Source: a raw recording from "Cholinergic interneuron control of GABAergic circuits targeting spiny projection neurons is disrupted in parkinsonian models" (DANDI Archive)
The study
Cholinergic interneurons release acetylcholine, which acts on GABAergic interneurons that regulate spiny projection neurons. The authors compare this circuit in control mice and mouse models of Parkinson's disease.

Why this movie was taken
It is one of many repeated trials from control and model mice, collected to measure electrically evoked acetylcholine release; it was not chosen for what it shows. Male C57BL/6 Parkinson's-model mouse (keyword: dopamine depletion; exact model not stated), mouse 1, slice 4, field 5, trial 2; 280 µm sagittal slice, live striatum. Two-photon imaging of GRAB-ACh3.0, a membrane sensor that brightens on binding extracellular acetylcholine. Left: fluorescence. Right: dF/F against the 3 s before the pulse, -20% (black) to +150% (white). The scanned disc is 50 µm across; black corners and central dot are unscanned. 193 frames, about 51 ms apart, 0 to 9.864 s. One electrical pulse is logged at 4.95 s; the bipolar electrode is outside the field. Three-frame smoothing slightly blurs onset times, spatial smoothing limits fine detail, and fine flicker is photon noise. Motion and bleaching are uncorrected. No scale bar or clock is mentioned.

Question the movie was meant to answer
Does the acetylcholine signal change around a single electrical pulse, and if so when, where, by how much and for how long?

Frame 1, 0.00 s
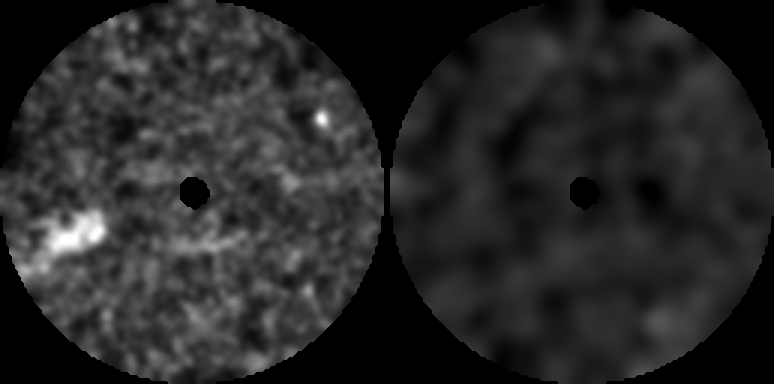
Striatal neuropil at rest fills this 50 µm disc, a feltwork of dendrites and axons in which the GRAB-ACh3.0 sensor sits on cell membranes and reports acetylcholine outside them. In striatum generally, most acetylcholine comes from sparse cholinergic interneurons, whose densely branched axons release it as the cells fire spontaneously. Acetylcholinesterase then clears it quickly, while muscarinic autoreceptors restrain further release. The transmitter also excites GABAergic interneurons through nicotinic receptors, thereby shaping the output of spiny projection neurons. Dopamine normally dampens cholinergic interneurons through D2 receptors, so its loss in a Parkinson's model could alter release or clearance. The coming pulse should depolarise local cholinergic axons directly, testing how much they release and how long the transmitter lasts.

For now the tissue is unstimulated: dF/F lies near zero across the field, and its faint patches are within what photon noise could produce. The sensor's resting fluorescence is diffuse and grainy, as expected of fine membranes packed together. The bright elongated patch and the small bright spot have no matching dF/F rise, so they probably mark dense sensor expression or autofluorescence rather than release. Because dF/F is relative to this baseline, ongoing acetylcholine tone could be present yet invisible.

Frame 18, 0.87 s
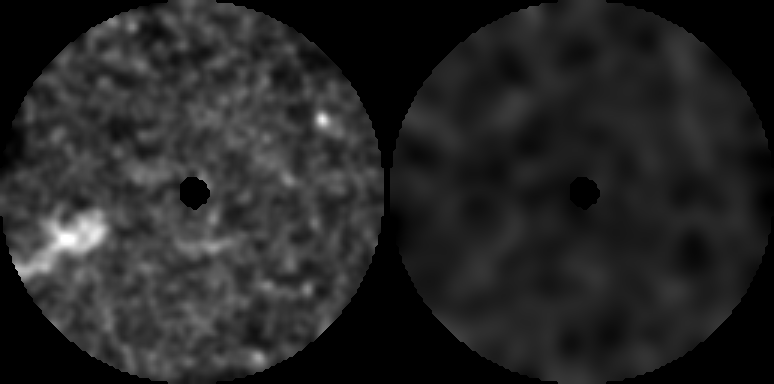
The striatal neuropil shows no acetylcholine transient in this first 0.87 s. The sensor's dF/F stays near zero, and its faint patches change place from one moment to the next, as photon noise would, rather than rising at one site and decaying there. This stretch precedes the 3 s used as baseline, so values near zero also suggest that neither ambient acetylcholine nor sensor brightness differs much between the two periods.

Cholinergic interneurons in slices often fire spontaneously at a few spikes per second, so their axons may still be releasing here. If so, the release is probably too small, too asynchronous or too quickly hydrolysed to stand out, though silent local axons would look the same. The bright elongated structure and the thin curved process below the centre hold their positions, so the tissue is steady enough for a later rise to be compared with this resting state.

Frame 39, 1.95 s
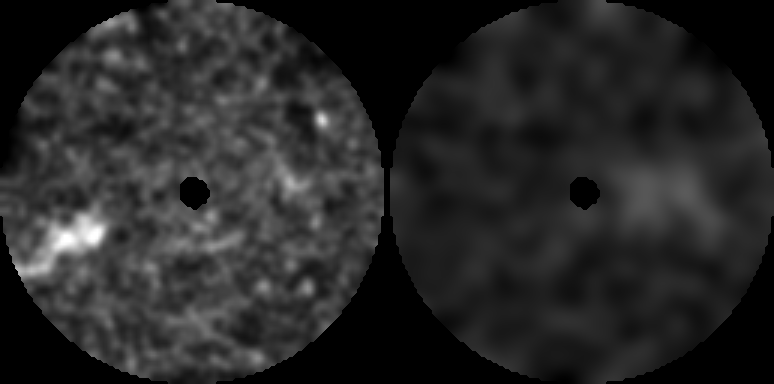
A patch of striatal neuropil beside the centre, roughly 15 µm across, has probably just received a spontaneous puff of acetylcholine, about 3 s before the pulse. The sensor there was at baseline at 1.75 s and by 1.95 s stands some 30% above it, broader and stronger than the earlier flicker, while the rest of the field stays near zero. A thin process within the patch also looks brighter in the raw fluorescence. The bright elongated structure and small spot have not moved, which argues against tissue drift.

A likely source is a spontaneously firing cholinergic interneuron whose axon has several varicosities here, with diffusion and the smoothing broadening the patch. Release confined to this patch would suggest that one axon branch, rather than the whole local population, was active. If it is release, hydrolysis should clear the signal quickly; its decay, not yet seen, will test that. This weakens the earlier picture of a quiet resting field: spontaneous release can apparently be large enough to see.

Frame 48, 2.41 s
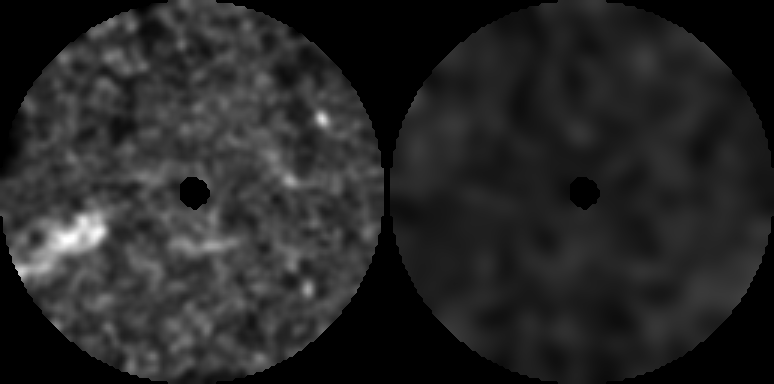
The released acetylcholine is being cleared: the sensor patch beside the centre peaks at 2.00 s and then fades with a time constant of about 0.25 s, leaving about a quarter of its peak at 2.26 s and little more than flicker by 2.41 s. This rise spanning several frames and then a smooth decay supports the earlier reading of spontaneous release over photon noise, and the stationary bright structures still argue against movement.

As the signal peaked at 2.00 s it had already stretched to about 20 µm and reached the nearby edge of the field, and it then became fainter and more diffuse. Acetylcholine may have diffused outward while acetylcholinesterase hydrolysed it, or neighbouring varicosities may have released slightly later; smoothing prevents a choice. Because the sensor must also unbind its ligand, free acetylcholine probably fell faster than the fluorescence.

The far side of the disc never joined in, so the release stayed local. This gives a small, brief spontaneous event against which to compare the evoked one. It falls within the baseline period, but is too short to raise that average by more than a few percent.

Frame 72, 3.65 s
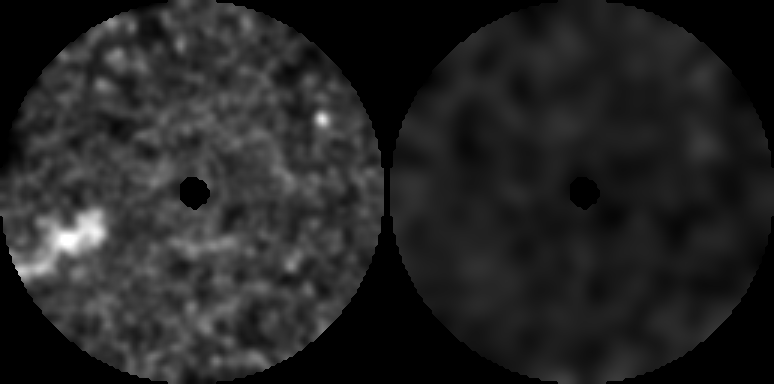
The neuropil has returned to rest and stays there: the patch that brightened at 1.95 s shows no second acetylcholine transient, and neither does the rest of the field. The sensor's faint patches, including one near the edge at 3.65 s, are no larger than the flicker between neighbouring moments. An event as long as the earlier one should have been caught, though a briefer or weaker one could have been missed.

This quiet spell of more than a second makes visible spontaneous release look sparse here. If the cholinergic axon behind the earlier event is firing at a few spikes per second, as these cells often do in slices, most of its spikes must release too little to detect. Low release probability or muscarinic autoinhibition could explain that, but so could irregular or paused firing; the sensor cannot separate them. The patch also shows no lingering elevation, so clearance kept up with that small release, and the baseline before the pulse is now nearly flat.

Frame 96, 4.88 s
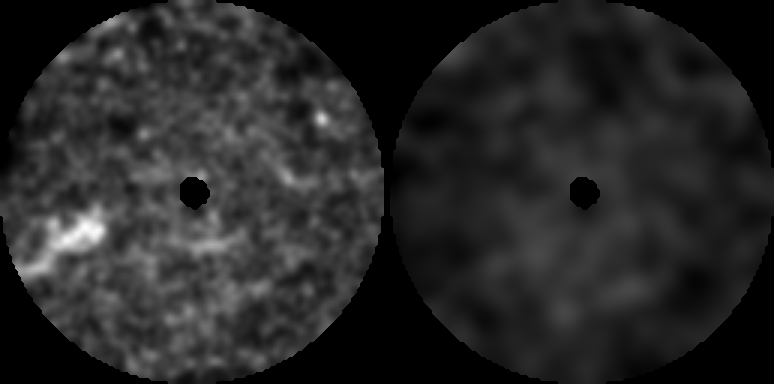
The striatal neuropil stays at rest until at least 4.83 s, with no acetylcholine transient beyond the sensor's flicker. By 4.88 s acetylcholine has probably begun to rise: the sensor stands about 10 to 15% above baseline around the centre, with small patches near 20%, while the periphery stays near zero. This rise is weaker than the spontaneous event but wider and more diffuse, as if many varicosities were contributing.

The pulse is logged about 70 ms later, so release cannot truly precede it if the pulse caused it. Smoothing over three frames can, however, carry a quarter of the next frame's signal backward into this moment. The central bias, which follows distance from the centre, would then reflect when each part of the disc was scanned relative to the pulse, rather than where axons released first. Another spontaneous event remains possible. If the pulse is responsible, cholinergic axons across the field should brighten strongly within the next few frames.

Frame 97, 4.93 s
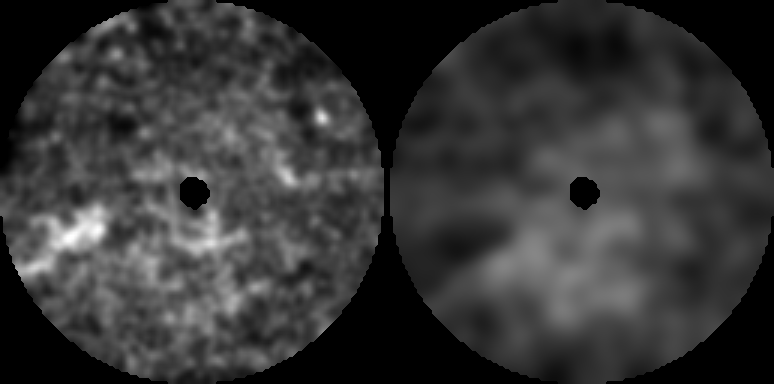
Acetylcholine is now rising across much of the neuropil, which fits many cholinergic axons releasing together after the pulse. In about 50 ms the sensor climbs from about 15% to 50% above baseline just below the centre, with about 25% elsewhere on the near side and much of the periphery at 10% or less. This exceeds the spontaneous event in size and extent, and the curved process below the centre brightens in raw fluorescence too. It strengthens the evoked explanation: the label still precedes the pulse by 20 ms, but the pulse falls within the time taken to scan this frame.

The rise grades with distance from the centre, as it would if the periphery were scanned before the pulse and the centre after it, so it need not mean that central axons released first. The stronger response below the centre could reflect denser varicosities or more sensor. The bright elongated structure barely responds in dF/F, sitting as a dark gap beside responding neuropil, so it is probably largely autofluorescent or holds sensor that acetylcholine does not reach. The slice also shifts by about 0.25 µm at the pulse, which can alter dF/F by a few percent beside this structure but cannot produce the field-wide rise. The peak is not yet established.

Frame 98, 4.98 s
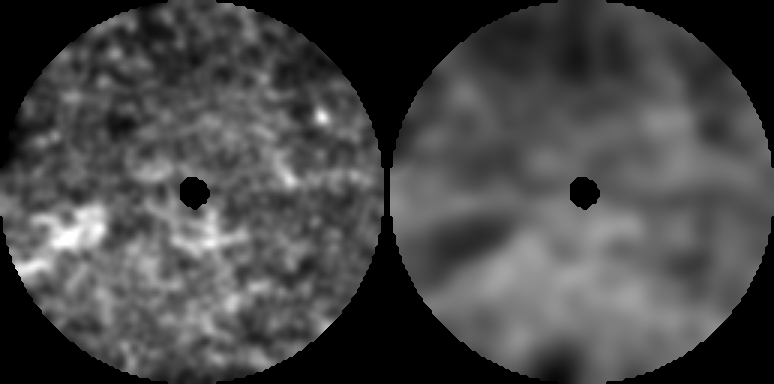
Acetylcholine signalling has now spread to most of the neuropil, as expected if a single pulse recruits many cholinergic axons at once. The sensor reaches roughly 45-70% above baseline in the half below the centre and about 20-40% across much of the other half, while small areas at two opposite edges lag near baseline. Neuropil at the edge beyond the elongated structure jumps from about 20% to nearly 60% in 50 ms. Varicosities there probably released locally, since diffusion from the brightest region would likely arrive weaker and later.

The edges catching up within one frame favours scan timing and smoothing as the source of the early central bias, although the stronger response below the centre persists and may reflect denser release sites or more responsive sensor. Release after one spike normally lasts only milliseconds, so this continuing climb probably owes much to slower sensor activation and the smoothing. The elongated structure still shows little dF/F, now with responding neuropil on both sides.

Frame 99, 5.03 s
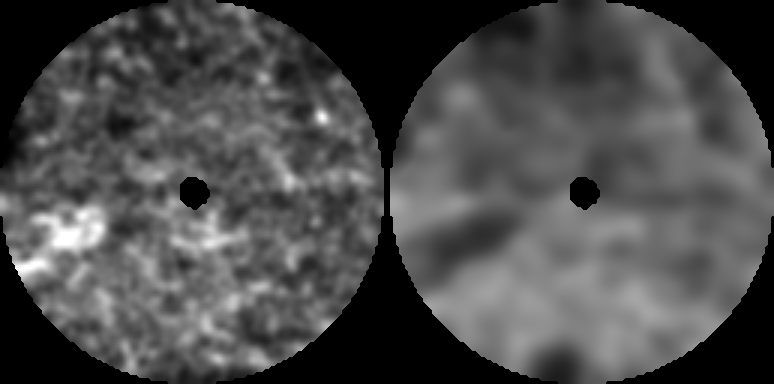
The evoked acetylcholine response is at its peak across the field, about 80 ms after the logged pulse. The rapid field-wide rise has given way to a patchwork of gains and losses. The sensor reads roughly 55-75% above baseline across most of the half below the centre, 25-45% across much of the other half, and just under 50% averaged over the whole disc. Neuropil at the periphery beyond the elongated structure gains another 10-15% to reach about 70%, while some neuropil beside and above the centre has begun to fade slightly. Synchronous release is probably over, and the signal now reflects a balance between sensor still binding acetylcholine and hydrolysis plus diffusion removing it. Late scanning of the edges could also contribute to their delayed gain.

The weaker response on the opposite side has not caught up, so timing alone cannot explain that difference. Likewise, small areas at two opposite edges remain near 10%. Their resting fluorescence is ordinary, which suggests sparse release, little responsive sensor or a non-neuropil structure there rather than a simple lag or dim tissue.

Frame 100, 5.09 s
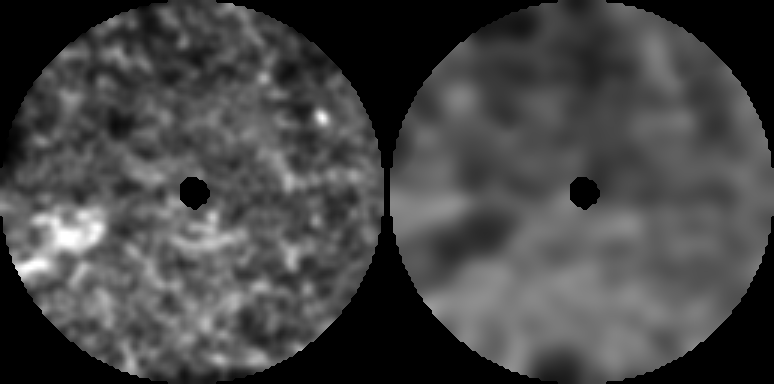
Clearance of acetylcholine now outpaces sensor activation across most of the neuropil, so the evoked response has passed its peak, reached within roughly 100 ms of the pulse. In about 50 ms the sensor loses some 10 percentage points in the half below the centre and about 5 in the other half, leaving roughly 45-60% above baseline in the first and 20-40% across much of the second. Acetylcholinesterase is probably hydrolysing the transmitter while diffusion dilutes it, with sensor unbinding setting part of the visible pace.

The fall is not quite uniform: neuropil at the edge beyond the elongated structure slips only from about 70% to just over 60%, a smaller fraction than elsewhere. It rose late, so later scanning could explain this, as could slower local clearance. The stronger and weaker regions otherwise keep their places as the signal fades, which favours lasting differences in release sites or sensor over a travelling wave. Little sign of further release appears, though a small delayed component could be hidden in the decay.

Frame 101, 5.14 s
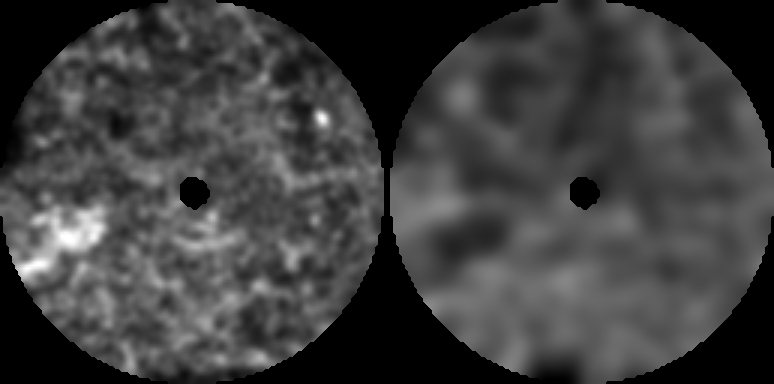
The neuropil keeps clearing acetylcholine. Most of the half below the centre drops from roughly 45-60% to 35-47% above baseline, and much of the other half sits near 15-30%. The late-rising edge beyond the elongated structure declines more slowly, from just over 60% to about 55%. Late scanning explains only part of that lag, and the slight tissue shift beside this bright structure could add a few percent, so slower local clearance is not yet excluded.

Losing about a quarter of the signal in 50 ms implies a decay of a few hundred milliseconds or less, broadly like the smaller spontaneous event. Acetylcholinesterase and diffusion thus show no sign of being overwhelmed by this larger release, although sensor unbinding may set the pace in both cases. Small spots below the centre fade less than their surroundings; denser release sites could explain this, but the differences are close to flicker. No second rise appears, so any delayed release, for instance from recruited circuits, is too weak to reverse the clearance.

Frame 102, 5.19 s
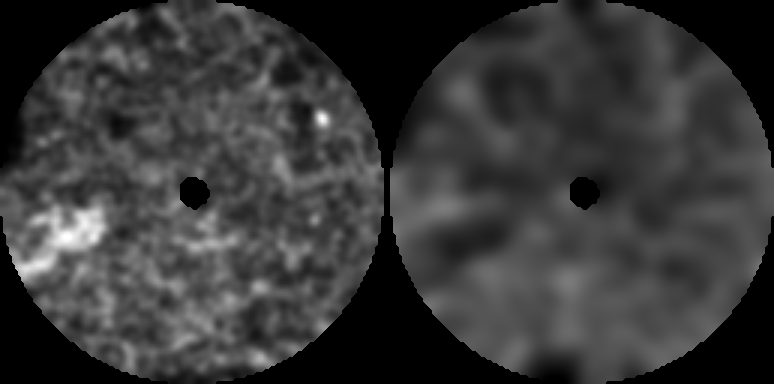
The neuropil is still clearing acetylcholine about 240 ms after the pulse. The sensor falls from roughly 35-47% to 26-37% above baseline across most of the half below the centre, and to about 10-25% across much of the other half, while the curved process below the centre dims in raw fluorescence. Losing a roughly similar fraction as in the previous step, rather than a fixed amount, fits a near-exponential decay with a time constant of about 200 ms. That is expected if acetylcholinesterase is unsaturated and diffusion assists, though sensor unbinding would also give this shape. In other striatal slices, a drug that inhibits acetylcholinesterase lengthened the decay of this sensor's signal after a single pulse without changing its peak [PMC13449880], so hydrolysis probably sets part of the pace here.

One spot in the neuropil well below the centre remains near 55%, whereas another just beside the centre has merged into its surroundings. The first could mark a cluster of release sites, but smoothing shares photons between these moments, so its persistence is weak evidence. The regional difference survives the decay, and no renewed release is visible.

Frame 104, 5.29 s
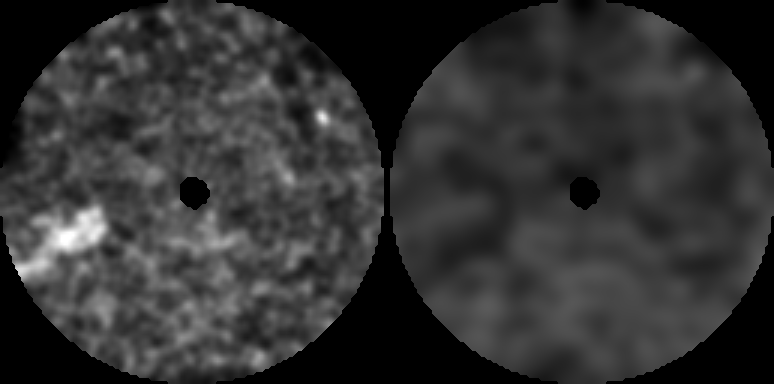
The neuropil is still clearing the evoked acetylcholine, and about 340 ms after the pulse the remaining signal is no stronger than the peak of the earlier spontaneous event, though far more widespread. Over 100 ms the sensor falls from roughly 26-37% to 18-28% above baseline in the half below the centre, and to about 8-17% across much of the other half. This fits the decay constant of about 200 ms or slightly more. Free acetylcholine has probably fallen further, so nicotinic receptors on GABAergic interneurons would have met a briefer pulse than the sensor shows.

The late-rising edge beyond the elongated structure drops from about 45% to below 20%, rejoining its surroundings, which argues against slow clearance there. The persistent spot well below the centre was still faintly visible at 5.24 s but has now merged into its surroundings, so it no longer supports a distinct release cluster. The broad regional difference remains, and no renewed release appears.

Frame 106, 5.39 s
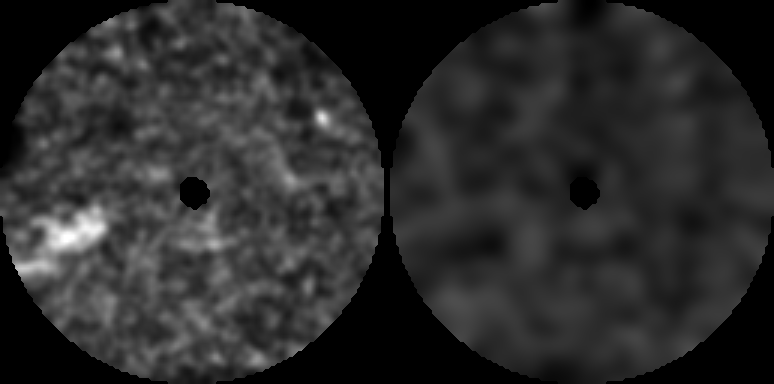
The neuropil has now cleared most of the evoked acetylcholine, and about 440 ms after the pulse the sensor is approaching its resting level. In 100 ms it falls from roughly 18-28% to 6-15% above baseline across most of the half below the centre, and to about 0-10% across much of the other half. Losing about half the remaining signal fits the earlier time constant of about 200 ms, with no slow tail yet to suggest that transmitter is lingering or still being released.

The regional difference is shrinking towards the flicker, as expected if both halves decay by similar fractions; clearance therefore appears similar, and the difference more likely lies in release or sensor response. A small area below and beside the centre stays near 20-25%, but this excess is too close to noise to call renewed release. The elongated structure remains near or slightly below baseline, consistent with a largely acetylcholine-insensitive signal.

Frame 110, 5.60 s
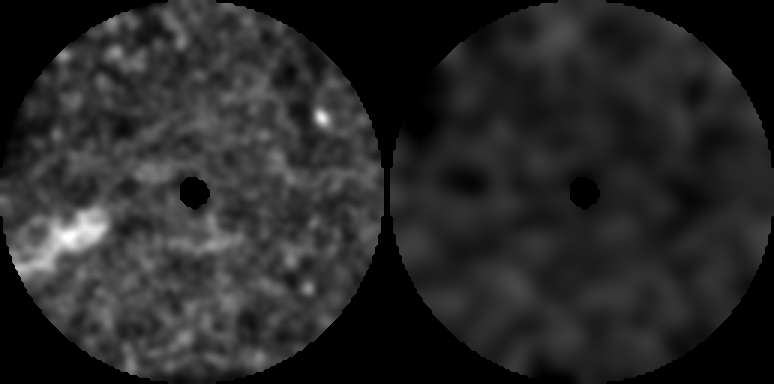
The striatal neuropil has cleared nearly all of the evoked acetylcholine by about 650 ms after the pulse. Over 200 ms the sensor falls to roughly 0-10% above baseline in most of the half below the centre, averaging about 6%, and to about 3% in the other half, now barely distinguishable from flicker. The time constant of about 200 ms predicts slightly less below the centre, so a weak slow tail is possible, from residual acetylcholine or slow sensor unbinding, but noise could account for it.

The gap at the elongated structure has largely disappeared because the surrounding neuropil has returned towards its level, as expected if that structure responds little to acetylcholine. A new low patch beside it and another at the nearby edge fall 15-20% below baseline. The slice is still displaced by about 0.2 µm from its position before the pulse, so these small, isolated dips more likely reflect movement or photon noise than a local loss of acetylcholine tone, since the rest of the neuropil shows no undershoot. No second release is visible.

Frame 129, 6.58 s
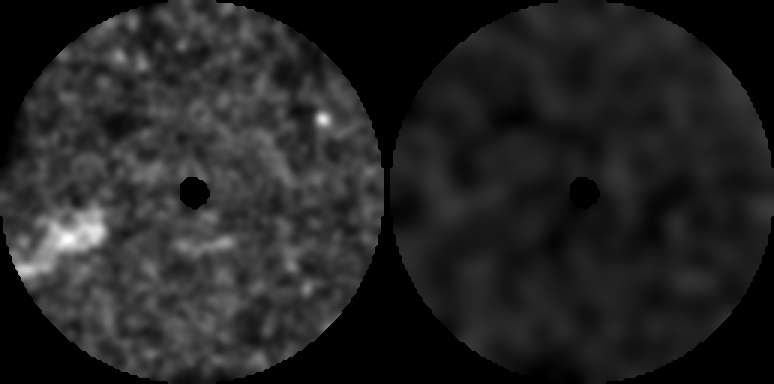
The neuropil has finished clearing the evoked acetylcholine and is back at rest. The last few percent of sensor signal below the centre fades into flicker between about 5.9 and 6.3 s, and by 6.58 s, roughly 1.6 s after the pulse, neither half of the field stands out. Any slow tail was therefore weak and brief, and could be late sensor unbinding as easily as residual transmitter. The low patch near the elongated structure had largely gone by 5.75 s, while the one at the edge faded and then briefly returned near 5.86 s. Meanwhile the slice was settling back towards its position before the pulse, which supports noise or movement over a local loss of acetylcholine tone.

No second release appears, either field-wide or as a local event like the one at 1.95 s. Cholinergic axons may be restrained by muscarinic autoinhibition or a pause in firing after the pulse, although M4 autoreceptors on these cells are reported to be reduced after dopamine lesion [PMC11578179]. A similar quiet spell occurred before the pulse, so this silence is not evidence of suppression. The field also shows no sustained undershoot. A pause would lower the signal only if ongoing release contributed measurably to baseline, so it could pass unseen here.

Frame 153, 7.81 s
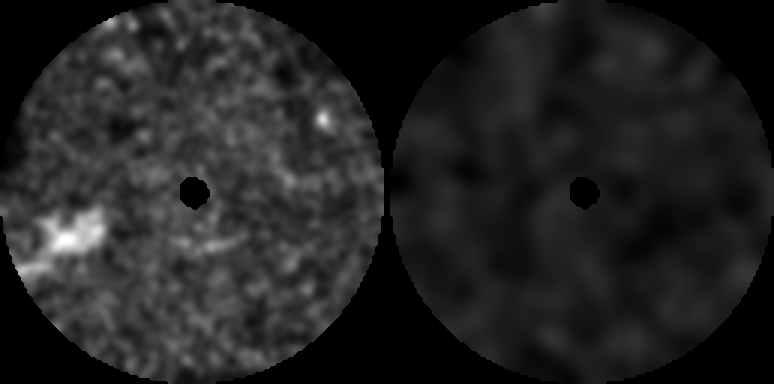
The striatal neuropil stays close to rest through 7.81 s, nearly 2.9 s after the pulse, with no field-wide or clear local acetylcholine transient. Two weak local brightenings come nearest. One near the edge beside the elongated structure builds to about 10-20% above baseline and drifts inward between 6.7 and 6.9 s. Another, about 5 µm across on the opposite side of the centre, reaches about 14% near 7.2 s. Each lasts several frames, so a little release from a few varicosities is possible, but both sit at the limit of the flicker and are much weaker than the event at 1.95 s. The small spot beside the centre at 6.99 s is briefer still and probably noise.

The otherwise steady level suggests that the single pulse left no lasting change in ambient acetylcholine large enough to detect, although slight bleaching could hide a small rise. The slice has by now settled to within about 0.05 µm of its earlier position, so movement is unlikely to be masking one. With just one probable spontaneous event so far, visible release looks rare here. Cholinergic axons may still be firing with releases too small or brief to see; whether they could answer a second pulse fully remains untested.

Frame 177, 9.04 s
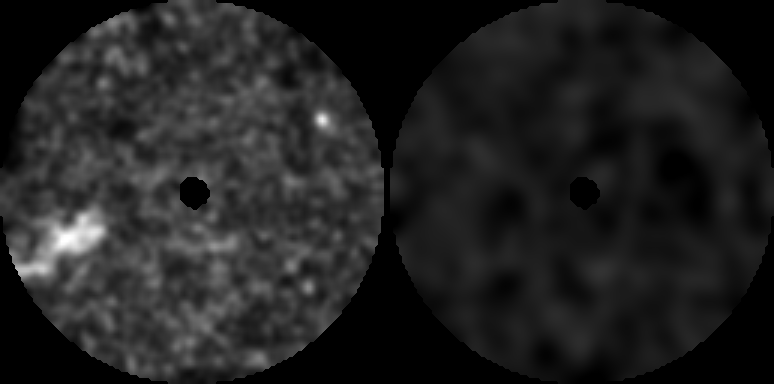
The striatal neuropil remains at rest to 9.04 s, about 4.1 s after the pulse, with no further acetylcholine transient seen. The sensor stays near baseline in both halves of the field. Small dips beside the centre at 8.22, 8.43 and 9.04 s occupy different places and do not persist, so they fit photon noise better than a local fall in acetylcholine tone.

The evoked response showed that release sites and working sensor cover most of this field, so the quiet cannot mean that either is missing. More likely, the cholinergic axons are firing rarely, or single spikes in a few of them release too little to detect, whereas the pulse made many release together. An event like the one at 1.95 s would probably have shown at least its decay here, but a briefer one could have been missed. One probable spontaneous event in about 9 s is too few to say whether the pulse changed its rate.

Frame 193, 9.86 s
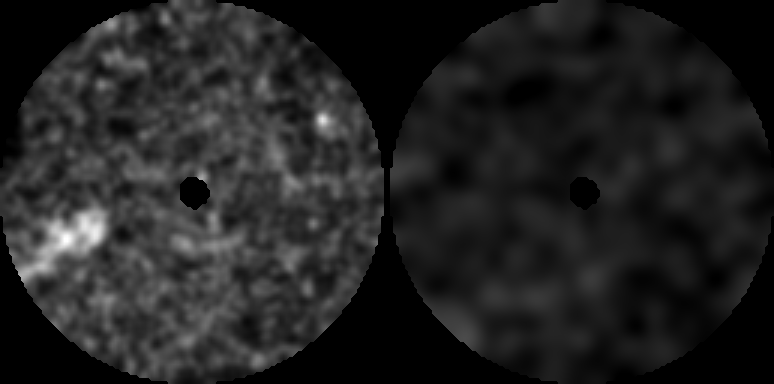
Shortly before the recording ends, the neuropil probably receives a second, weaker puff of spontaneous acetylcholine. A spot below the centre brightens from 9.61 s, broadens into a patch about 15 percentage points above its preceding level by 9.66-9.71 s, and has mostly faded by 9.81 s. A separate spot near the edge on the same side of the field reaches about 25-30% at 9.71 s and fades with it. The slice is still at this time, and the patch rises and falls over several frames well beyond the usual flicker, though less strongly than the event at 1.95 s. Both sites lie where the evoked response was strong, so one cholinergic axon with varicosities at both places may have fired, or two may have released together. The two probable events, about 8 s apart and in different places, suggest that visible spontaneous release is rare but not confined to one site.

The lasting picture is of one field-wide release after the pulse, peaking within about 100 ms at roughly 55-75% in the stronger half, then cleared with a time constant near 200 ms. Acetylcholinesterase, diffusion and sensor unbinding probably shape that decay together. This single trial cannot show whether dopamine depletion altered it.

